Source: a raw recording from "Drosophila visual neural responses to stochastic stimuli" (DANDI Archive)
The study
The authors image neurons of the motion-detection circuit in the optic lobe of living fruit flies by two-photon microscopy during visual stimulation. They alter ion channel expression in single cell types to ask how the timing of excitatory and inhibitory inputs affects the speed tuning of motion detection.

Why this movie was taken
It is one recording of many, collected to measure responses of individual cell types with and without such manipulations; it was not chosen for what it shows. It films Tm3 axons (excitatory medulla inputs to T4, the light-edge motion cells) in a female fly with RNAi against the calcium channel cacophony in Tm3. Other recordings are from control flies. One grey panel shows GCaMP6f, brighter when calcium rises. The clip covers 59.69 s (195 frames, about 0.31 s apart, each averaging 4 raw frames at a stated 13 Hz; the series header says 3 Hz), so faster changes are blurred. It is an excerpt, raw frames 725-1504 of 11577. What was shown to the fly during the clip is not stored. Stripes or uniform flicker are probably stray stimulus light. Frames appear already motion-corrected, which can leave black margins and jumps; bleaching is uncorrected, contrast fixed, scale unknown, orientation possibly rotated or mirrored.

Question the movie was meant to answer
How, if at all, does calcium in Tm3 axons change over time during visual stimulation when cacophony is targeted by RNAi?

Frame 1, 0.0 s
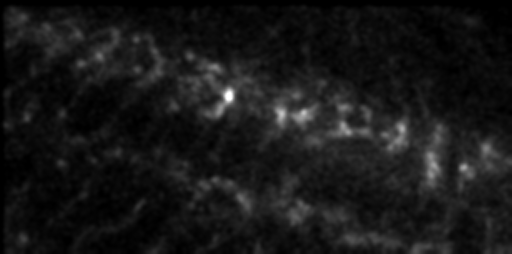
Tm3 neurons repeat across the fly's medulla and together cover the visual field. In other work, each spans several columns and sits at column borders, so it cannot be assigned to one column (PMC5435463). Tm3 cells receive input mainly from the lamina neuron L1, depolarise when light increases, and release acetylcholine from axon terminals in the deep medulla onto T4 dendrites, supplying one of the excitatory inputs T4 combines with delayed excitation and inhibition to detect moving light edges. Depolarisation opens voltage-gated calcium channels in the terminal, and the calcium that enters triggers release. Cacophony is the pore-forming subunit of the main presynaptic channel of this kind, so RNAi against it should reduce or reshape calcium entry, unless knockdown is partial or other channels compensate.

The terminals here hold enough GCaMP6f signal to be seen at rest or in mid-response: a chain of separate clusters runs obliquely across the neuropil, probably repeated Tm3 terminals in one layer, with thin neurites and a fainter second band that may be another arbor layer. One compact varicosity far outshines the others, through higher calcium or more indicator. A single frame cannot separate these, nor show what knockdown has changed; change over time will tell which terminals are active.

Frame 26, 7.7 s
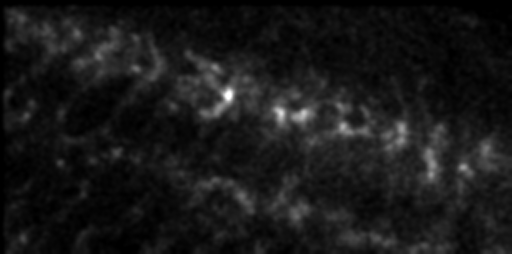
The Tm3 terminals hold a nearly steady calcium level over these eight seconds: the chain of boutons keeps its order of brightness, and no cluster rises or falls beyond the flicker between frames. GCaMP6f normally loses its signal within about a second once calcium is pumped out of the cytoplasm, so the compact varicosity, still the brightest, was not caught in one brief transient at the start. It more likely holds more indicator or densely packed membrane, or keeps sustained high calcium. Faint neurites in and below the second band come and go without a matching change in their neighbours, which fits slight focus drift better than calcium signalling.

This quiet does not show that the knockdown silenced the terminals. The stimulus may have offered these columns little light increase, brief responses may be averaged away, or reduced Cacophony may leave calcium entry too small to see; only control recordings could separate these.

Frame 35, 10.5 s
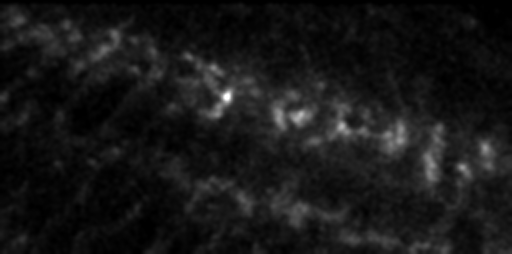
The Tm3 terminals still show no calcium response that stands out from the frame-to-frame flicker. The compact varicosity remains the brightest throughout, and its neighbours along the chain keep roughly their earlier levels, so no column shows the rise and decay expected after a strong light increase.

In the last frame one bouton of a close pair looks dimmer while its partner holds. At the same moment, thin processes between neighbouring clusters and in the second band become easier to trace, and the varicosity looks slightly smaller. Calcium could differ between boutons, but outlines changing together in both layers fit a small shift of the brain through the focal plane better, bringing slightly different membrane into view.

The steady signal is therefore probably mostly resting GCaMP6f fluorescence, set by resting calcium and indicator content. It cannot reveal how much Cacophony remains, because that channel's contribution would show mainly when the terminals depolarise.

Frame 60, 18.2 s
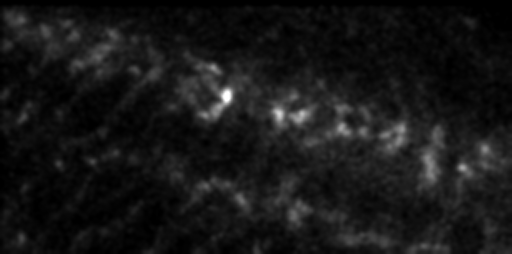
The Tm3 terminals go through another eight seconds without a clear calcium transient, either in one column or across the chain. The bouton of the close pair that had dimmed has regained its signal and now matches or slightly exceeds its partner, while the compact varicosity looks full-sized again. This joint recovery supports the earlier reading of a small focal shift, although a modest calcium rise in that one bouton cannot be excluded. A thin process rising from the second band comes and goes while the boutons near it hold steady, again more like membrane crossing the focal plane than signalling.

If the stimulus was a rapidly varying random pattern, as the dataset title suggests, each column would probably receive brief, uncorrelated light increases. Their small calcium responses could disappear into the averaging and noise even with Cacophony intact, so this steadiness still says little about how far the knockdown reduced calcium entry.

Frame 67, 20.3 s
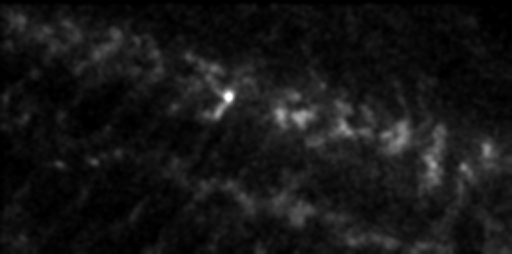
The Tm3 terminals show no calcium response over these two seconds, but those in one half of the array, from the end of the chain to the compact varicosity, lose about a sixth of their signal, in both layers. The slow, shared fall fits gradual focal drift, although a small drop in resting calcium could look the same. Then the arbor changes appearance together within about a third of a second, probably because the brain moved. In the last frame the varicosity becomes smaller and rounder, the neurite joined to it narrows, one bouton of the close pair fades more than its partner, and fine processes appear beside the chain. The same combination accompanied the dip at 10.5 s, and its return strengthens the focal-shift reading: the fly's brain probably slips briefly to a slightly different depth, perhaps as muscles in the head contract.

In other work, darkening makes L1 release glutamate that inhibits Tm3, which should dim a terminal without reshaping its outline or revealing new processes. No terminal shows a clear rise, so calcium entry under Cacophony knockdown remains untested here.

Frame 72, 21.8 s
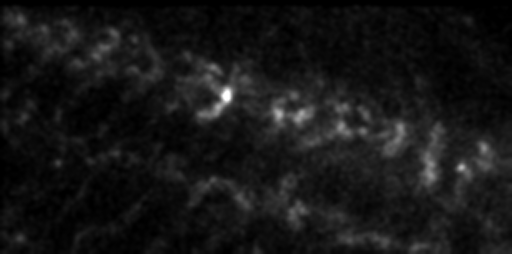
The Tm3 terminals return toward their earlier shapes over about half a second and then hold them, which fits the brain settling back to its previous depth better than calcium entering the boutons. The compact varicosity regains its elongated outline and its attached neurite thickens again during this interval, while the faded bouton of the close pair comes back level with its partner. Renewed calcium entry should brighten terminals without restoring their shapes. The slower dimming of half the array has not yet reversed: it reaches its low near 21 s, so it outlasts the brief slip and may be a separate, slower drift.

One small bouton near the far end of the chain is a weaker candidate for signalling: it brightens modestly and stays brighter for about a second, while the bouton beside it fades slightly. Independent calcium levels in adjacent columns could do this, but so could a slight tilt of the tissue. No terminal shows a clear rise and decay, so what Cacophony knockdown does to evoked calcium entry remains unseen.

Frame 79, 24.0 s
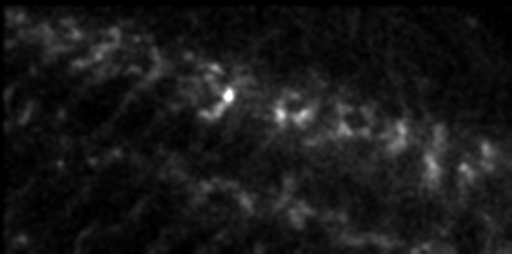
The Tm3 terminals in the half of the array that had slowly dimmed now regain their signal, by about a fifth over two seconds, with no single bouton rising and decaying. The shared, gradual recovery in both layers mirrors the fall and fits slow focal drift, although a small return of resting calcium cannot be excluded. The compact varicosity stays brightest and keeps its elongated neurite, and the close pair trades slight differences in brightness.

The small bouton near the far end of the chain now looks a weaker candidate for signalling. It dims by 22.2 s, brightens again around 23.7 s and is softer in the next frame, so its changes resemble frame-to-frame flicker more than a response with a rise and decay. Many outlines soften together at 22.8 s, and by 24.0 s the arch in the second band looks broken while thin oblique processes, possibly axon shafts linking the layers, become easier to trace. Such simultaneous changes in both layers again suggest slight brain movement.

With no evoked rise to measure, the remaining Cacophony current in these terminals is still untested.

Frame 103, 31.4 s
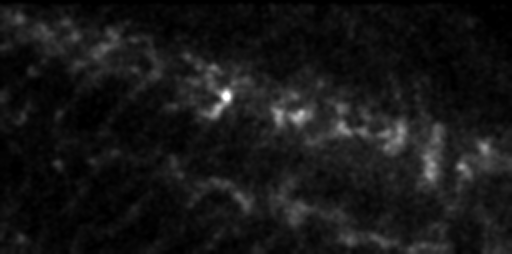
One Tm3 process in the main chain probably takes up calcium briefly: near 26.8 s the bend of a curved process about doubles its signal within two frames and is back at rest by 27.4 s. Its neighbours, the compact varicosity and the second band do not change with it, so this looks like a short, local calcium entry, by residual Cacophony or another channel, rather than a slip in depth. It is a single event, and without the stimulus record its cause is unknown. The other terminals stay near the same level.

By 31.4 s the appearance seen at 10.5 and 20.3 s has returned: the varicosity is rounder, its neurite shorter, and the same bouton of the close pair is dimmer while its partner holds. A thin bridge between two clusters farther along the chain stands out again, and the arch in the second band becomes a continuous process. The same changes recurring in both layers suggest that the brain moves repeatedly between similar positions. That bouton's repeated dimming is therefore poor evidence of falling calcium.

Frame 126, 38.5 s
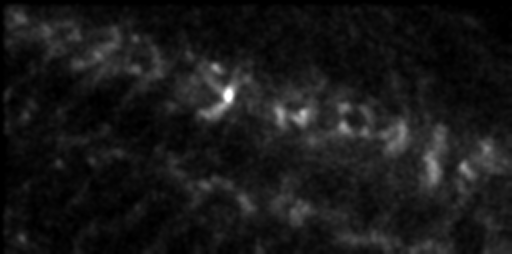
The Tm3 terminals show no clear calcium rise and decay for another seven seconds, while brain movement again changes which parts of the arbor are in focus. One bouton of the close pair sinks to about a fifth below its level before this interval, lowest near 33 to 35 s, while its partner holds; this same bouton dims whenever the focus slips, so drift is likelier than falling calcium. The compact varicosity regains its elongated outline and attached neurite by about 33.8 s and largely holds them. At 38.5 s a second process joining it to a small bouton nearby becomes sharp, so the varicosity probably sits at a branch point, which would pack extra membrane and indicator there. The small bouton looks brighter too, but its neurite sharpens with it and the arch in the second band breaks up, favouring refocusing over calcium entry.

Farther along the chain, one cluster forms a ring of boutons around an unlabelled centre, as it has since the start. In other work, Tm3 processes lie in the spaces between the columns that Mi1 defines (PMC5435463), so the centre may be such a column's core, filled by other cell types. Evoked entry under Cacophony knockdown remains unmeasured.

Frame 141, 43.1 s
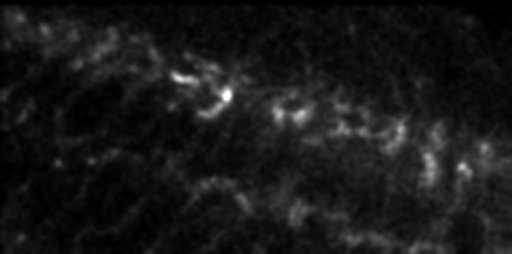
One short Tm3 process beside the compact varicosity now gives the strongest candidate so far for a local calcium rise. Between 42.5 and 43.1 s its signal reaches about three times its resting level, bringing it above every terminal except the varicosity, while the varicosity, its elongated neurite and the close pair of boutons stay near their earlier levels. A depolarised branch could do this if calcium entered through remaining Cacophony or another channel and stayed confined to it.

Refocusing is an unlikely explanation, because the rest of the chain keeps its usual appearance in this frame and earlier brain movements never revealed anything this bright here. A decay in place would strengthen the case for calcium.

Earlier in the interval, several boutons at the end of the chain beyond this process brighten together by about a quarter from roughly 39 s and fall back by 42 s. That could be a modest shared calcium rise, or tissue tilting through the focal plane; their gradual, joint change does not decide it. The varicosity's second process stays faintly traceable, supporting the branch-point reading.

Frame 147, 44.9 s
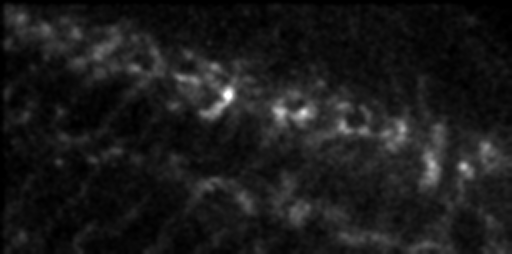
The short Tm3 process beside the compact varicosity now loses much of its signal in place, making a brief local calcium transient the best reading of its brightening. It is brightest at 43.1 s, still strong but slightly softer at 43.4 s, then falls through 43.7 and 44.0 s to a faint process by 44.3 s, keeping roughly the same position and course. It has not fully cleared: at 44.9 s it brightens slightly again, to about twice its resting level. A rise within one or two frames and a loss of half the extra signal in under a second fit GCaMP6f reporting a short calcium entry followed by clearance, perhaps with a little entry continuing. The varicosity, its neurite and the close pair stay near their levels meanwhile, so the signal stayed within one branch or one cell.

The arbor softens broadly at 43.4 s, so movement contributes, but the process fades mainly after the other outlines sharpen again, which weakens refocusing as the whole explanation. If this was calcium entry, this process can still admit it under knockdown, through residual Cacophony or another channel. One event, with no known stimulus, cannot show whether light evoked it or how much the knockdown reduced it.

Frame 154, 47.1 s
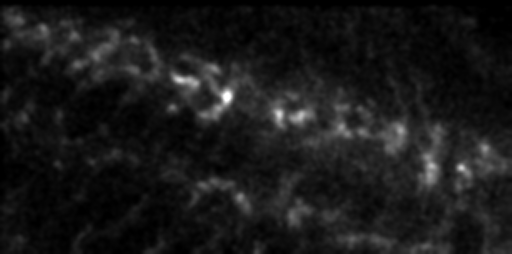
The short Tm3 process beside the compact varicosity probably takes up calcium again, about four seconds after its first brightening. It falls to a little above rest by 45.5 to 46.2 s, is traceable again at 46.5 s, then brightens steeply through 46.8 and 47.1 s along the same course. The varicosity, its elongated neurite and the close pair hold roughly steady, so this again looks confined to one branch or one cell, as expected if a local input depolarised it. A small bouton nearby brightens on the same schedule and may belong to the same arbor.

The second process joining the varicosity is sharper by 47.1 s, so slight refocusing may add to the picture. However, the rest of the chain keeps its usual appearance through the rise, and earlier slips in depth never made this process bright, which favours calcium. Whether the knockdown shrank these rises cannot be judged here.

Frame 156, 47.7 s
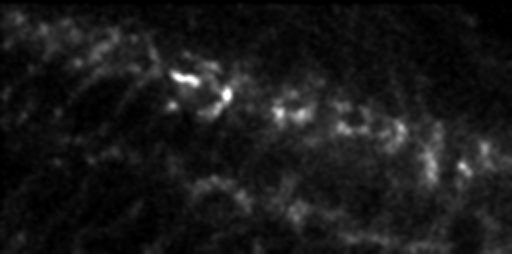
The short Tm3 process beside the compact varicosity is still gaining calcium, about a second after its second rise began. It brightens at each step from 47.1 to 47.7 s until its whole length rivals the varicosity, with the dimmer half nearest the varicosity catching up with the other. It reaches about five times its resting signal, against about three in the first event. GCaMP6f reports a single brief entry within a few hundred milliseconds, so this longer climb probably reflects sustained or repeated depolarisation, with entry outpacing clearance. The first event had already begun to fade a frame after its peak.

The small bouton nearby climbs in step, to about three times its own resting level, which suggests that it belongs to the same arbor. The varicosity and the close pair hold nearly steady, so the rise remains local. The rest of the chain keeps its usual appearance, which speaks against refocusing as the main cause. Some route for calcium entry thus probably persists under knockdown, through residual Cacophony or another channel.

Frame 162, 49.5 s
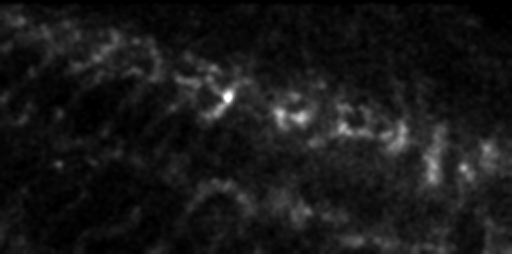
The short Tm3 process beside the compact varicosity now clears its second calcium load, so entry has probably stopped or fallen below the rate of removal. It is still near its peak at 48.0 s, drops steeply through 48.3 and 48.6 s, and is only diffuse by 48.9 s. Its whole length fades in place over about a second, much like the first event, as expected if buffering and pumps lower cytoplasmic calcium and GCaMP6f follows.

The small bouton nearby fades on the same schedule, which strengthens the suggestion that it belongs to the same arbor and shares its depolarisation. The varicosity, its neurite and the close pair stay nearly steady, so the decay is local. At 49.5 s the process reappears as a thin, dim outline while other processes sharpen, which looks like refocusing of resting membrane.

Two rise-and-decay cycles in one place make calcium signalling under knockdown likely, but whether light drove it, and whether Cacophony loss reduced it, remains unknown.

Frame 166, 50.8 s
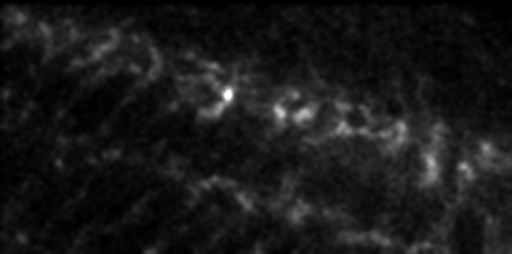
The short Tm3 process beside the compact varicosity ends this interval near its resting calcium level, after one small bump. At 49.8 s its outline briefly brightens to about twice its resting signal, then weakens at 50.2 s and merges into diffuse signal by 50.5 and 50.8 s. This bump is far smaller than the two earlier rises. It could be a weak further calcium entry, much like the one seen at 44.9 s as the first rise decayed, or resting membrane coming into focus; one frame does not decide. By 50.8 s the oblique, shaft-like processes near the second band are sharper and the close pair of boutons looks more clearly separated, while the varicosity and its neurite keep their levels.

That contrast helps judge the two larger events: refocusing here changes how clearly the process is outlined, but does not make it rival the varicosity. The near-quiet after the second rise suggests intermittent depolarisation of this branch rather than sustained calcium entry. Why it pauses cannot be told without the stimulus record, and a pause says nothing about how much Cacophony is left.

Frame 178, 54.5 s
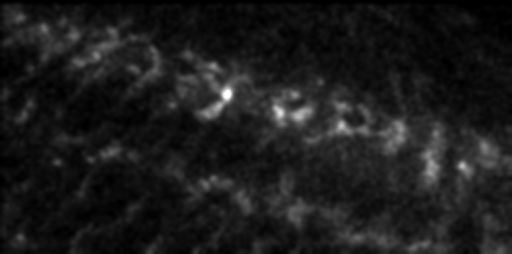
The Tm3 terminals stay near their resting calcium level for most of these four seconds, then some begin to brighten in the last frame. The short process beside the compact varicosity stays at rest until 54.2 s, so its two large rises do not continue as a regular four-second rhythm, although two events are too few to say whether its drive was periodic, random or unrelated to light.

At 54.5 s boutons in the second band roughly double their signal within a third of a second, and the oblique shafts beside them stand out as well. In the same frame the faint background between the labelled arbors begins to rise, as it would if stray stimulus light came on during the frame. Tm3 cells depolarise to light increases in other work (PMC6845231), so this may be the start of a light response. Refocusing is a weaker explanation, because the varicosity, the ring of boutons and most clusters at the other end of the chain keep their outlines and levels.

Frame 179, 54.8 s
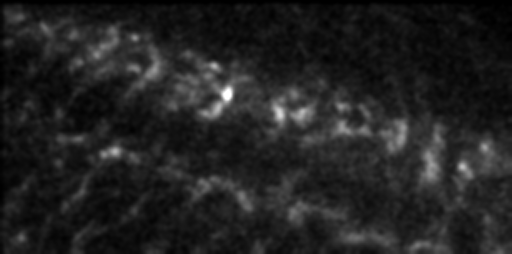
The Tm3 neurons in one half of the array now take up calcium together, probably in response to light coming on. Within a third of a second a bouton in the second band reaches more than four times its resting signal, the oblique shaft below it lights up, the bend of the curved process in the main chain more than doubles, and the diffuse patch and small bouton beside the compact varicosity about double. At the same time the background rises across the whole field, even where there is no labelled arbor. Calcium in Tm3 cannot do that, so this is probably stray light from the stimulus screen switching to a brighter level.

Boutons, shafts and both layers brightening at once is what depolarisation of several neighbouring cells should produce. The brain did not visibly slip: the ring of boutons, the brighter close-pair bouton's partner and the clusters beyond keep their shapes and rise little above the added background. They may view a part of the visual field that changed less, or respond too weakly to see. Calcium entry thus persists in these Tm3 cells under Cacophony knockdown, through residual Cacophony or another channel.

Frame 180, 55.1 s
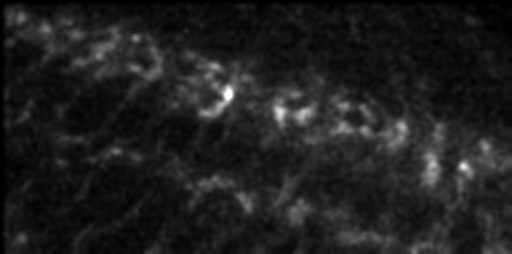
The Tm3 neurons that had just taken up calcium now clear it quickly, while the background stays high. The bouton in the second band loses about two thirds of its added signal within a third of a second, the shaft below it falls further, and the bend of the curved process and the diffuse patch beside the compact varicosity lose more than half of theirs. All of them fade in place and together, as expected when entry stops and pumps and buffers lower calcium. A field still lit while the terminals already decay fits a transient response to the light increase, which is how Tm3 answers a flash in other work (PMC6845231).

The compact varicosity and its neurite still form one continuous arc and change little. Some outlines shift slightly, so small movement may contribute, but a slip in depth would not dim boutons, shafts and both layers along one common time course. One response cannot show whether knockdown made it smaller or faster than normal.

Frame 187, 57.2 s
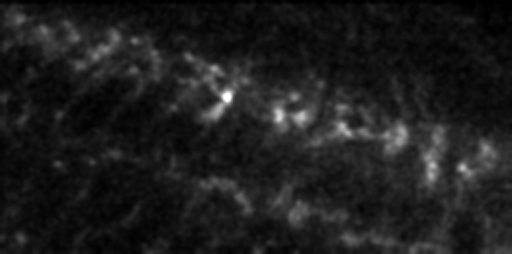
The Tm3 neurons finish clearing the calcium of their shared response, most of it by 55.4 s, and then stay near rest although the background remains raised. If that background is stimulus light, the cells signalled its onset more than its continued presence. One bouton of the close pair behaves differently: it keeps brightening until about 56.6 s, to roughly a quarter above its earlier level, while its partner and the varicosity hold. That may be a slow, sustained calcium rise, but this bouton is also the one most sensitive to focus, so drift remains possible.

At 57.2 s the brain probably slips back to a depth it has visited before. The varicosity is rounder and its neurite shorter, the same bouton dims while its partner largely holds, and a thin bridge links the ring of boutons to the next cluster. This is nearly the combination seen at 31.4 s, with parts of it at 10.5 and 20.3 s, so I read the dimming as refocusing rather than a fall in calcium.

The short process beside the varicosity has had no further large rise; its modest brightening at 54.8 s went with its neighbours' response.

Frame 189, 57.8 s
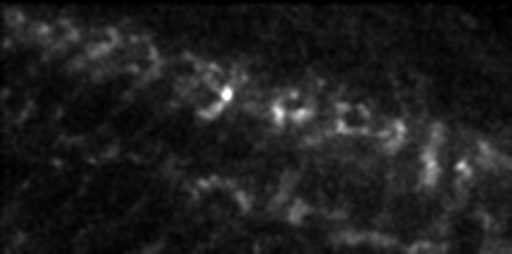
The Tm3 terminals stay near their resting calcium level while the brain probably starts to settle back from the depth reached at 57.2 s. The neurite joined to the compact varicosity lengthens into a curved process over two frames, and the varicosity itself stays about as bright. In the close pair, the bouton that had dimmed stretches sideways more than it brightens, and its partner holds. Calcium entry should brighten a terminal in place, so this looks like a different slice through the same arbor.

The return is uneven. The ring of boutons is crisper around its dark centre by 57.8 s, yet the next cluster thins into a hook and the outermost cluster fades, while the arch in the second band regains one limb. A slight tilt of the tissue could do this without any column signalling.

The cells that responded near 54.8 s stay quiet while the background remains raised, which again fits a response to the light's onset rather than to its level. Evidence for calcium entry under Cacophony knockdown now rests on that shared response and on the earlier local rises.

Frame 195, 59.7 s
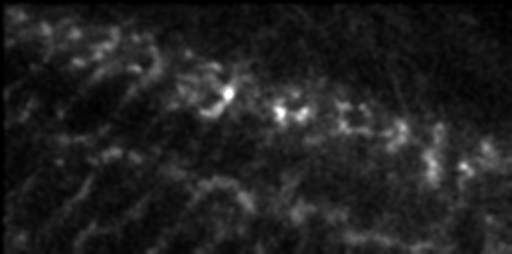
The Tm3 neurons in the same half of the array probably take up calcium together a second time, in the last frame, about five seconds after their first shared response. The boutons of the second band rise to more than twice their resting signal, the same oblique shafts stand out, the diffuse patch beside the compact varicosity almost doubles, and the small bouton and curved process follow. The varicosity, the ring of boutons and the far clusters barely change, so a slip in depth is unlikely. The background, raised since 54.8 s, shows no clear new step, so a changing pattern on an already lit screen may have driven this response, or it arose without light. The clip ends before any decay.

Over the minute, Tm3 calcium was mostly steady, with brief local rises near 27, 43 and 47 s and shared ones at 54.8 and 59.7 s. Calcium entry therefore persists under cacophony RNAi, through residual Cacophony or another channel. The 54.8 s response was probably evoked by light. Whether knockdown made it smaller, rarer or slower needs the stimulus record and matched control flies.

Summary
Tm3 neurons relay light increases to T4. Depolarisation opens calcium channels in Tm3 terminals, calcium entry releases acetylcholine, and GCaMP6f reports the rise. Here the chain of boutons and the second arbor band stayed near a steady level for most of the first 54 s, apart from slow variations of 10 to 25% that may be focal drift. A compact varicosity remained brightest throughout without a clear transient.

Local rises came first. A curved process about doubled its signal for under a second near 26.8 s. A short process beside the varicosity reached about three times its resting level at 43.1 s and five times at 47.7 s, each decaying in place.

At 54.5–54.8 s many boutons and shafts in one half of the array brightened together, as the background rose across the whole field, probably stray light from a brightening stimulus. The response had mostly decayed by 55.4 s, while the background stayed high. The same cells brightened again at 59.7 s.

Repeated joint changes in outline (10.5, 20.3, 31.4 and 57.2 s) form a different pattern and more likely reflect brain movement.

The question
The movie answers this partly. Under cacophony RNAi, Tm3 calcium still rises: locally in single branches, and across neighbouring cells when light probably came on. Calcium entry therefore persists, through residual Cacophony or another channel, although release from internal stores could contribute. The 54.8 s response was transient, as Tm3 flash responses are in unmanipulated channels (PMC6845231).

The movie does not show what the knockdown changed. In another cacophony-RNAi fly of this dataset, similar background steps each come with a Tm3 transient across most of the array. Both other RNAi flies and three controls varied far more than this fly, so its quietness cannot be blamed on the knockdown. Matched stimuli, a measure of knockdown and faster imaging are needed.

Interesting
1. Only half of the array responded at 54.8 and 59.7 s. The other cells may view an unchanged part of the screen, or knockdown may differ between cells. I favour the first, with low confidence. Mapping receptive fields in the same plane would test it.

2. The short process's two large rises came without a background step, and the second climbed for about a second while the first peaked within two frames. Local stimulus features or spontaneous depolarisation could drive them. Confidence that these are calcium is fairly high, in their cause low. Stimulus timing and repeated trials would tell.

3. One cluster formed a ring around a dark centre from the first frame onward. Tm3 processes lie between the columns that Mi1 defines (PMC5435463), so the centre may be a column core. The outline is sure, its meaning a moderate guess, since dim Tm3 membrane could fill the centre. Co-labelling Mi1 axons or T4 dendrites would identify the contents.

